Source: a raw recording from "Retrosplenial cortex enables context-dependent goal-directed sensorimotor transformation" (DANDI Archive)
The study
Thirsty head-fixed mice learn to lick for water after a brief deflection of one whisker, but only in one of two alternating background noises; licking after a tone is always rewarded. The authors image the left dorsal cortex to ask how context changes the flow of activity from sensation to movement.

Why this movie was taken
It is a calcium-insensitive control. Awake mouse PB198 carries a marker taken to be tdTomato (inferred; the file says GFP and blue excitation), so changes reflect blood, movement or stray light, not calcium. Widefield through the cleared skull, single cells not resolved. One dF/F panel, grey from -4.9% (black) to +5.5% (white), relative to each pixel's 25th percentile; no haemodynamic, motion or bleaching correction applied here. Anterior right, lateral up, midline along the bottom; the top right corner is outside the brain. Pixels 27.8 µm. 200 frames, 0.15 s each (15 raw frames averaged), 0-29.85 s. Pink noise (whisker not rewarded): whisker deflections at 2.9 and 16.8 s, no lick response; tone at 29.1 s, first lick about 29.5 s, water. Other movements are not listed.

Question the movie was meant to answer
Without a calcium indicator, does brightness change during the task, where and when, and does any change coincide with the listed events?

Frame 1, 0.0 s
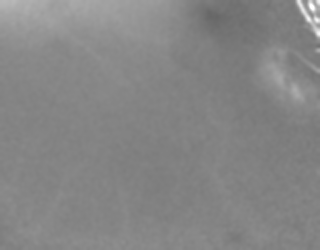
The left dorsal cortex of an awake, thirsty mouse is being viewed through its cleared skull, with somatosensory areas toward the lateral side, motor and frontal areas anteriorly, and visual and retrosplenial areas posteriorly. In mice generally, whisker input travels through brainstem and thalamus to barrel cortex, then to motor areas that can promote licking. Here pink noise signals that the whisker is unrewarded, whereas the tone still earns water. The marker, taken to be tdTomato, does not sense calcium, so spikes cannot directly brighten it. Haemoglobin, however, absorbs excitation and emitted light: when arterioles dilate, the added blood dims the tissue, usually over about a second or more, while movement shifts vessels and edges at once.

No listed event has yet occurred, and most of the cortex sits close to its own low baseline, as its nearly even grey shows. Faint, slightly brighter branching lines probably mark surface vessels that hold less blood than at baseline or have moved slightly. The posterolateral margin and a patch at the anterolateral edge are brighter. The patch's fine, sharp structure beside the non-brain corner favours displacement or stray light over regional blood flow, but one frame cannot decide. This is the reference against which the deflections and the lick can be compared.

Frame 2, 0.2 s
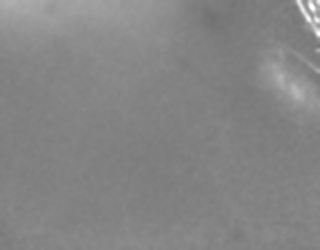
The cortex stays close to its baseline, with no regional brightening or dimming across somatosensory, motor or retrosplenial areas, as expected so long before the first whisker deflection. The pale tracery of surface vessels over posterior and medial cortex weakens a little in this 0.15 s step but has not gone. So small a change cannot separate the causes: the brain may have shifted slightly beneath the skull, with breathing or a small body movement as candidates, or these vessels may be slowly regaining absorbing blood. Neither is measured here.

The posterolateral margin is also slightly dimmer. The anterolateral patch brightens slightly and its two brightest parts begin to merge, while its place and extent hardly change. That fits altered light or slight movement at least as well as a local flow response, although one step cannot exclude a slower vascular component underneath.

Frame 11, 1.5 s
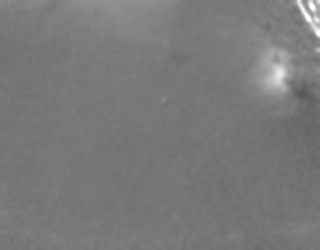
The animal or its brain probably moved before any task event. The anterolateral patch brightened steadily from about 0.3 s, passed the top of the +5.5% scale by 0.9 s and stayed there through 1.2 s. By 1.5 s it had collapsed to a small spot with a dark area just anterior and medial, and the thin line beside it was gone. A gradual local loss of blood could match the rise in timing, but not this sudden collapse into paired bright and dark areas. Changing stray light or a shifted edge fits better. A tiny bright-dark pair appearing in mid-cortex by 1.5 s also suggests that the tissue was displaced.

The rest of the cortex dimmed almost evenly, by nearly one percentage point, in uneven steps from about 0.45 s to a low at 1.35 s, then partly recovered in the single step to 1.5 s. More blood in the tissue could suit the slower fall but not so quick a rebound, so a change in illumination probably contributes. With the first deflection still 1.4 s away and no calcium sensor, neither change reports a whisker response.

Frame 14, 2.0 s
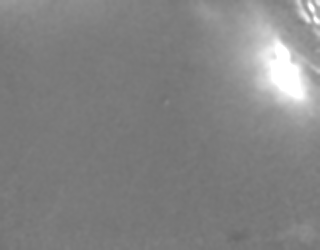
The animal or something near its head probably moved again, about a second before the first deflection. Within one 0.15 s step the signal at the anterolateral cortical edge fell below the -4.9% limit. It stayed there through 1.8 s, then flipped above +5.5% by 2.0 s. Arterioles cannot fill and empty tissue this fast, so local blood flow is now a poor explanation for this patch, including its earlier rise. Stray light or a shifting edge fits better, and the fine structure in the non-brain corner changes along with the flip. A face or body movement could cause this, but none is recorded.

The dark and bright phases both fade gradually into neighbouring frontal and lateral cortex, so this control's signal there is contaminated well beyond the patch. Meanwhile posterior and medial cortex brightened slightly at 1.7 s, its faint vessel lines reappeared as at 0.0 s, and both had largely subsided by 2.0 s. Such a quick return favours slight displacement or changed illumination over altered blood volume.

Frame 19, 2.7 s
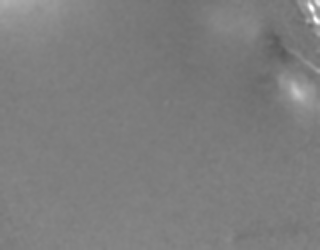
The disturbance at the anterolateral edge is dying away before any whisker input, probably as the animal or the stray light settles. The patch stayed saturated through 2.1 s, fell sharply by 2.2 s, then declined more slowly to a small spot. By 2.7 s a dark area had opened posterolateral to it, whereas at 1.5 s the dark area lay anterior and medial. This shifting geometry fits a moving edge or light source better than vessels at a fixed site. The mid-cortical bright-dark pair faded too, as if the tissue were returning toward its reference position.

The posterolateral margin brightened progressively instead. A slow loss of absorbing blood could do this, but so could tilt or light, and one channel cannot separate them. Elsewhere the cortex changed little, at most brightening faintly.

With the deflection about 0.2 s away, frontolateral cortex therefore has no stable baseline: a continued fall there afterwards could be mistaken for a whisker response.

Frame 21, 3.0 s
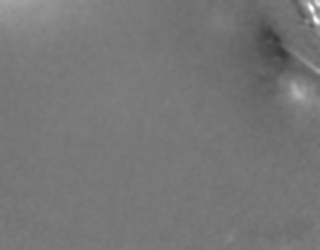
The first whisker deflection arrives during this interval, but barrel cortex shows no focal change. That is expected: the marker cannot report the spikes, and blood flow evoked by a brief touch usually takes around half a second or more to build. A vascular response, if there is one, should appear over the next second or two.

What changes is the disturbance already under way. The dark area at the anterolateral edge, open before the stimulus, deepens mostly by 2.9 s and then spreads only slightly into frontolateral cortex, while the neighbouring bright spot shrinks. This continues the earlier trend, so the overlap with the deflection is probably coincidence, though a small facial reaction adding to it cannot be excluded.

The wider cortex also dims slightly and almost evenly, mainly in that same step. Such speed and uniformity fit illumination or stray light better than arteriolar filling, and resemble the dimming before any event. The posterolateral margin stays bright.

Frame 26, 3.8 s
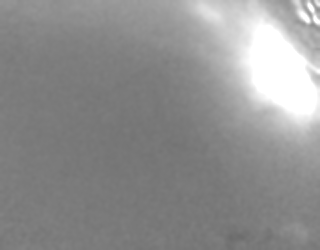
The animal, or something near its head, probably moves again 0.4-0.9 s after the deflection. At the anterolateral edge the dark area deepens until 3.5 s, falling below the scale, turns largely bright by 3.6 s and exceeds +5.5% by 3.8 s. A swing of more than 10% in about 0.3 s is too fast for vessels. A smaller spot farther back along the lateral margin also goes from dark to bright, slightly later, as if an edge or stray light swept along it.

The same reversal occurred around 1.7-2.0 s without a stimulus, so the whisker need not have caused this one, although a startle or facial reaction remains possible.

The wider cortex dims by 3.3-3.5 s, then brightens broadly by 3.8 s, following the patch's sign and favouring a shared optical cause. Barrel cortex shows no distinct focal dimming to suggest touch-evoked dilation, but a small response could be hidden by this drift.

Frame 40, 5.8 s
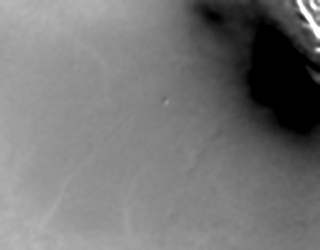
The mouse probably moves again by 5.8 s, almost 3 s after the deflection and with no listed event nearby. The anterolateral signal spreads along the lateral margin at 4.1 s, shrinks to a small spot that holds through 4.8-5.1 s, weakens by 5.6 s, then drops below -4.9% within about 0.3 s. The mid-cortical bright-dark pair and the vessel lines reappear with this drop, so the brain itself was probably displaced slightly beneath the optics, and not only the stray light altered.

Posterior and medial cortex brightens as the edge darkens, as it did at 1.7 s. This weakens my 3.8 s argument that the wider cortex follows the patch's sign; tilt or redistributed light could produce opposite changes.

The quieter spell, about 2 s after touch, falls when touch-evoked dilation could still dim barrel cortex, yet no focal dimming stands out there. Any blood response is therefore small compared with these movement-like signals, or hidden by them.

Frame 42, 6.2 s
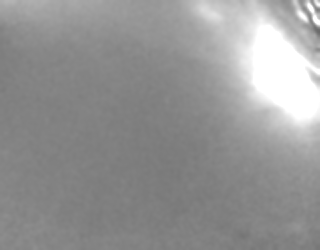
The mouse, or whatever disturbs the light near its head, probably swings back from the displacement at 5.8 s. The mid-cortical bright-dark pair has almost gone by 6.0 s, and the vessel lines fade then and are lost by 6.2 s, as if the brain were returning toward its reference position. Over the same 0.3 s the anterolateral edge goes from below -4.9% to above +5.5%, far too fast for arterioles to empty.

The bright area fills nearly the same outline as the dark one did, so this is probably a fixed, optically sensitive zone at the preparation's edge that changes sign, more than an edge sweeping across cortex as I suggested earlier. The lateral spot again reverses a step later. Posterior and medial cortex dims while the edge brightens, supporting tilt or redistributed light over a uniform lamp change.

This is the third such reversal, after those near 1.8 and 3.6 s. Only the second closely followed the deflection, so touch is not required to produce them.

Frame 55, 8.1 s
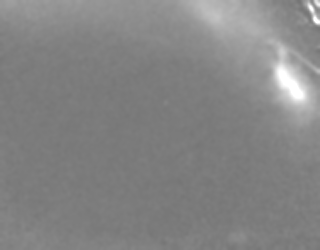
The mouse has probably settled into a quieter posture. The anterolateral signal collapses from above +5.5% to a small, weak spot by 6.5 s, brightens again by 6.8 s, then keeps nearly the same shape through 8.1 s. This resembles the lull at 4.8-5.1 s and suggests a preferred resting position between movements.

With the edge steady, a slower change emerges: the wider cortex is brightest around 6.5-6.8 s and dims by 8.1 s, as does the posterolateral margin. Unlike the abrupt reversals, this pace would suit blood volume rising after movement, as reported in other awake mice, but drifting illumination could do the same. It is broad and begins more than 3 s after the deflection, so it is not a focal touch response.

Faint vessel lines appear at 6.5 s, fade, return by 7.5 s and disappear again while the edge spot holds. They are therefore a weaker sign of large displacement than I implied; breathing or small vessel changes could contribute.

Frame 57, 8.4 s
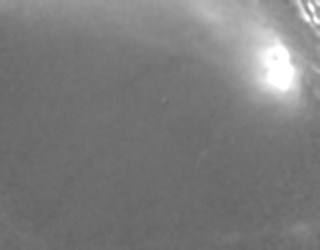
The mouse's quiet spell ends with what is probably a brief twitch and a return to a different posture, about 5.5 s after the deflection and with no listed event nearby. The anterolateral edge goes from saturated bright at 8.1 s to moderately dark at 8.2 s, then above +5.5% again at 8.4 s. Vessels could not empty, fill and empty again in 0.3 s, so this is not blood flow.

The returning bright area is rounder and lies farther posterolateral than the resting spot, which weakens my 6.2 s idea of a fixed zone that only changes sign; an edge or light source probably shifts too. The mid-cortical bright-dark pair re-forms faintly, supporting slight brain displacement.

The wider cortex dims further, mostly in the last step as the edge brightens. This repeats the opposition seen near 6.2 s and is quick for blood volume, so tilt or redistributed light probably adds to the slower decline.

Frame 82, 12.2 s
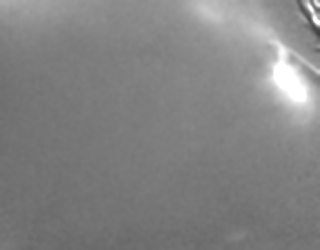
The mouse probably makes another brief movement around 10.5 s, more than 7 s after the deflection and with no listed event nearby. The anterolateral glow first spreads along the lateral margin at 8.7 s and shrinks to a weak spot by 9.9 s while the mid-cortical bright-dark pair fades, as if the brain had returned close to its reference position. The glow regrows in one step by 10.2 s. At 10.5 s it collapses to a weak bright area with a dark one just anterior and medial, much as at 1.5 s, and the pair reappears. By 11.1 s it reaches its largest extent, joining the lateral spot, then contracts by 12.2 s to almost the shape it had at 10.2 s. Vessels could not empty and fill this fast, and the returning pair points to displacement.

The wider cortex brightens as the edge weakens at 9.6 s, but brightens again as the edge regrows, by about 0.7 percentage points in the single step to 10.8 s, and dims by 11.6 s. The opposition I stressed at 6.2 and 8.4 s is therefore not a fixed rule; probably posture and light contribute separately. That step is too quick for blood volume, although the slower drift around it could include some. Nothing focal appears in barrel cortex.

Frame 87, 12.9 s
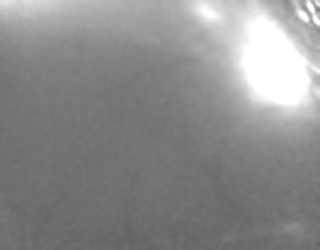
The mouse probably twitches again after a brief rest, about 10 s after the first deflection and 4 s before the second, so no listed event explains it. The anterolateral spot holds nearly still through 12.4 s and swells slightly at 12.6 s. It then drops below -4.9% by 12.8 s and spreads far beyond its resting outline above +5.5% by 12.9 s. As with the bright-dark-bright sequence near 8.2 s, arterioles cannot empty and refill tissue at this pace.

The dark phase sits almost exactly over the resting bright spot, while the following bright phase extends farther laterally and posteriorly. Probably one sensitive site at the edge is combined with a shifting edge or light source, rather than either alone.

Medial cortex dims by 12.6 s, recovers slightly at 12.8 s and dims again, with faint dark vessel-like lines following the same course. More blood could darken vessels, but this quick reversal favours slight displacement. Barrel cortex shows no separate focal change.

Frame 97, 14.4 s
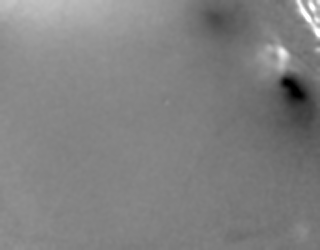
The mouse probably moves about 2.5 s before the second deflection, with no listed event nearby. The anterolateral brightening spreads along the lateral margin by 13.2 s, joining the lateral spot, then shrinks over about 0.8 s. By 14.1 s its anteromedial part has turned dark. At 14.25 s that part and the lateral spot are darkest, the former below -4.9%, while a weak bright spot remains just posterolateral; by 14.4 s the dark area is already shrinking. The fine structure beyond the brain edge rearranges at 14.1 s, again favouring movement or stray light.

Posterior and medial cortex follows a different course. It stays dim through about 13.95 s, with dark vessel-like lines clearest at 13.7-13.95 s although the edge has already shrunk. Dark lines that outlast the edge change could reflect vessels filling after movement, as reported in other awake mice (PMC9010417). However, cortex brightens and the lines fade mainly in the one step to 14.25 s, when the mid-cortical dot also turns from dark to bright. That is too quick for blood volume, so displacement or light explains at least the fading.

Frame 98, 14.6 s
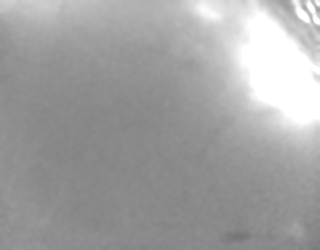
The mouse probably makes another abrupt movement about 2.2 s before the second deflection, so no listed event accounts for it. In a single 0.15 s step the anterolateral edge goes from partly below -4.9% to above +5.5% over a much larger area, taking in both the dark part and the weak bright spot beside it. Arterioles cannot empty tissue this fast. The lateral spot turns bright in the same step, so the one-step lag I noted at 3.8 and 6.2 s is not consistent, which weakens the idea of an edge sweeping backward.

The glow fades gradually into frontolateral cortex, and the wider cortex brightens slightly with it, as stray light or altered illumination would do. Near the frontal midline, a faint dark streak deepens into a short, elongated patch. This is probably a midline vessel displaced or refocused, although one channel cannot exclude a blood contribution. Barrel cortex shows no separate focal change.

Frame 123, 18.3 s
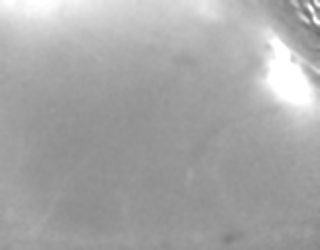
The second deflection, at 16.8 s, reaches a mouse that has probably just moved. The anterolateral glow shrinks through 15.9 s, collapses at 16.05 s and by 16.2 s is a bright spot beside a dark one, then spreads along the lateral margin by 16.5 s, all before touch. It contracts by 17.1 s, collapses again to the same bright-dark arrangement by 17.7 s and is saturated once more by 18.0 s. A dip and rebound also followed the first deflection, somewhat sooner, so a facial reaction is possible. However, the nearly identical swing 0.6 s before this deflection shows that touch is not needed, and two trials cannot separate the two.

Barrel cortex shows no distinct focal dimming 0.9-1.5 s after touch, when dilation could appear; the wider cortex is instead brighter by 18.3 s, with pale vessel lines. A small dark streak in lateral cortex sharpens, but was faintly present beforehand, so it is probably a vessel.

The posterolateral margin brightens steadily from about 16 s, despite the edge's collapse and return. Falling blood volume could do this, as could tilt or light, but its start before touch argues against a whisker response.

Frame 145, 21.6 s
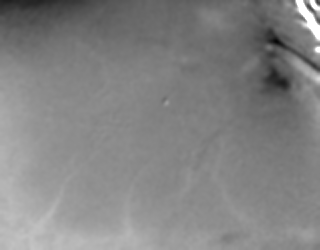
The mouse probably makes its largest movement so far, peaking about 3.8 s after the second deflection with no listed event nearby. The anterolateral edge falls from saturated bright to mildly dark by 18.9 s, dips briefly below -4.9% at 19.05 s, recovers by 19.5 s and is below scale again from 19.65 s. By 20.6 s the darkness engulfs frontolateral cortex while the posteromedial margin exceeds +5.5%. Opposite changes across the cortex suit head or brain tilt, or redistributed light. Darkness spans the lateral margin by 20.9 s, then largely clears by 21.6 s. The mid-cortical bright-dark pair and fine relief sharpen with the darkness, supporting real displacement. The pair reverses its polarity between 20.7 and 21.0 s and stays reversed, so the brain probably swings past its reference position and has not yet returned.

The posterolateral margin stays bright through 20.4 s, although fading, and then falls below scale within a single 0.15 s step, so the falling blood volume I allowed at 18.3 s is now a weaker explanation. Pale vessels and broad brightening build from about 18.5 to 19.4 s, before the main movement, so some blood loss remains possible. Barrel cortex shows no separate touch-like dimming, but this disturbance could hide one.

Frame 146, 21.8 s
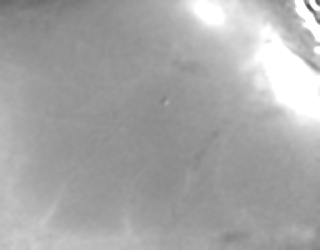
The mouse probably rebounds from its large movement, or something near its head moves again, about 5 s after the second deflection and 7 s before the tone. In one 0.15 s step the anterolateral edge flips from its last dark remnant to well above +5.5%, and the lateral spot saturates with it. Arterioles cannot empty tissue that fast.

The mid-cortical bright-dark pair barely changes through this flip, so the brain probably stays near its displaced position while the light reaching the edge changes. At 5.8 s I took the pair's return with an edge reversal as a sign that both were displaced together; here they separate, which makes stray light the better explanation for this edge signal.

The glow grades into frontolateral cortex, while pale posterior and medial vessel lines fade and the dark lateral and frontal midline streaks become a little clearer. Slight refocusing or vessel filling could contribute. Barrel cortex shows no separate focal change.

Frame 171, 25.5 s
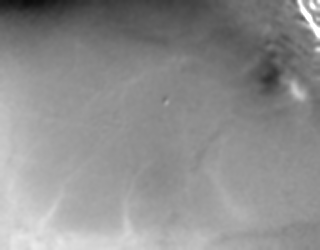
The mouse probably moves twice more, with no listed event nearby. First, in the single step to 22.05 s, posterior and medial cortex dims by about two percentage points and its branching vessels turn dark, while the anterolateral glow stays saturated and the mid-cortical pair persists. Both recover by 22.4 s. Vessels cannot fill and empty so fast across the whole cortex, so a change in light or focus is more likely, and vessel contrast alone cannot report blood.

The glow spreads along the lateral margin at 22.9 s, when the pair is faint, and collapses in one step by 23.7 s. The pair returns with reversed polarity, and by 24.0-24.3 s darkness covers lateral and frontolateral cortex while the posteromedial margin exceeds +5.5%. This repeats the opposition and displacement at 20.6 s, and again suits tilt or redistributed light. The darkness mostly clears by 24.9 s, with the pair reversed back, although the posterolateral margin stays dark.

The vessels running toward the midline, probably draining veins, pale by 23.7 s, peak with the darkness and remain pale at 25.5 s. Mostly they pale in step with the surrounding cortex, as light would cause. Falling blood content could contribute to what persists, but a lasting shift or tilt could too. Barrel cortex shows no separate focal change.

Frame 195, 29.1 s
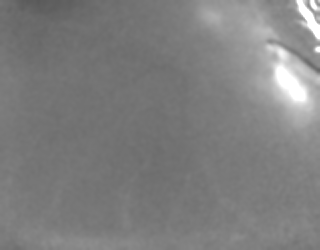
The draining veins probably return toward baseline as the mouse settles before the tone. The interval opens with another abrupt disturbance: at 25.65 s posterior and medial cortex dims by two percentage points or more, the pale veins almost disappear and the anterolateral edge brightens, then all largely reverse by 25.95 s. That is too quick for blood and is probably movement or light. The edge then turns from dark to saturated bright between 26.1 and 26.6 s as the mid-cortical pair disappears.

Afterwards the signals slow. From about 26.9 to 28.2 s the veins stay almost equally pale while the surrounding cortex dims by about one percentage point; then they weaken by 28.5 s and are faint by 29.1 s. Veins that pale and darken with the cortex, as at 25.65 s, suit light, but veins that keep their contrast while cortex dims do not follow that rule. This tips the balance I left open at 25.5 s modestly toward a vascular contribution: less blood, or perhaps more oxygenated blood after movement, then recovery. Drifting light or focus remains possible.

The edge glow contracts steadily from 26.7 s, probably as posture settles, and the posterolateral margin partly recovers. The tone therefore arrives at a quieter, nearly even cortex, with the first lick still about 0.4 s away. Neither the glow nor the vein change can be a response to it.

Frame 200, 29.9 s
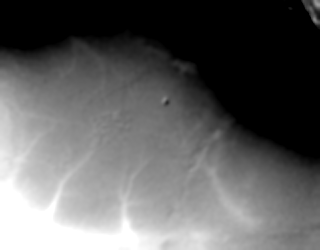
The mouse probably starts a face, jaw or body movement in response to the tone, then licks for water. By 29.3 s, soon after the tone and about 0.2 s before the first detected lick, the anterolateral edge has dropped from saturated bright to below -4.9%, and darkness already reaches across frontolateral cortex. It spans the lateral margin by 29.4 s and is widest around 29.6 s, while the posteromedial margin exceeds +5.5% from 29.4 s. Orofacial movement commonly precedes tongue contact with the spout, so this lead needs no neural signal. The mid-cortical pair returns with the same polarity as at the peaks of the movements at 20.6 and 24.0 s, supporting a similar brain displacement with tilt or redistributed light.

The draining veins turn pale over two steps, by 29.4 s, along with the cortex around them. That is too fast for blood volume to be the main cause here, although it does not settle their slower course before the tone.

This is the control's clearest coincidence with a listed event, although similar patterns at 20.6 and 24.3 s had none. In mice with a calcium sensor, such a change could be mistaken for lick-related activity. The movie ends too soon to show a slow blood response to licking or water.

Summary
In mice generally, whisker touch excites barrel cortex and then motor areas that can promote licking. This mouse's marker does not sense calcium, so the movie shows none of that spiking, only optical effects of blood, movement and light. The anterolateral cortical edge reversed repeatedly, swinging between below -4.9% and above +5.5% near 1.8, 3.6, 6.0, 12.8 and 14.4 s, with smaller or one-sided reversals near 8.2, 10.5, 16.2 and 21.8 s. Most took 0.15-0.3 s, too fast for vessels. A quieter posture held around 6.8-8.1 s. Around 20.6, 24.3 and 29.6 s, darkness covered lateral and frontolateral cortex while the posteromedial margin brightened, probably as the mouse moved and the brain tilted or light was redistributed. The last change began after the tone and just before the first lick. At 22.05 and 25.65 s posterior and medial cortex dimmed by about two percentage points for one or two steps, with draining veins darkening or losing their pallor. Slower changes, including the dimming at 6.8-8.1 s and the vein pallor that outlasted its surroundings around 27-28.5 s, may include blood. Neither deflection (2.9, 16.8 s) produced distinct focal dimming in barrel cortex.

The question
Yes: without a calcium indicator, brightness changes greatly. The anterolateral edge changes throughout, and lateral, frontolateral and posteromedial cortex during the largest disturbances. The clearest coincidence is with tone and licking: cortex is nearly even at 29.1 s, frontolateral cortex is dark by 29.3 s, and the pattern is widespread at 29.4-29.9 s. Another control mouse from the same study shows a similar pattern at both of its rewarded licks, again starting just before the first lick. Swings also follow the deflections (3.3-3.8 and 17.1-18.3 s), but similar ones occur without them, including one 0.6 s before the second deflection and the wide patterns at 20.6 and 24.3 s. The movie answers clearly whether and where brightness changes, but only partly when in relation to events: one tone, two deflections and no movement record cannot establish cause or separate blood, motion and light.

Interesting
1. Draining veins pale and darken both quickly (22.05, 25.65, 29.3 s) and lastingly (23.7-28.2 s, interrupted at 25.65 s). Mostly they follow the cortex around them, as stray light would cause by raising dF/F most over veins, where baseline fluorescence is low. From about 26.9 to 28.2 s they instead stay pale while the cortex dims, so lower blood content or more oxygenated blood may contribute. I favour light or movement for the fast part and am unsure about the slow part. Raw intensities and two-wavelength reflectance would separate them.

2. The patterns at 20.6, 24.3 and 29.6 s are almost identical in shape, with the same direction of brain displacement near their peaks, although only the last accompanies a listed lick. As the other control mouse shows a similar pattern with licking, the mouse probably repeats a lick-like orofacial or postural movement, sometimes without reward. I am moderately sure of a shared movement, but not which. Synchronised face and body video with brain registration would test it.

3. Barrel cortex shows no distinct touch-evoked dimming; relative to its surroundings it changes by less than about 0.2%. In other mice carrying tdTomato, a brief whisker stimulus also evoked no clear response (PMC8285666). One brief deflection may recruit little dilation, or movement signals may hide it. Two trials leave this uncertain; averaging still trials, corrected for movement, with haemoglobin-sensitive reflectance would tell.

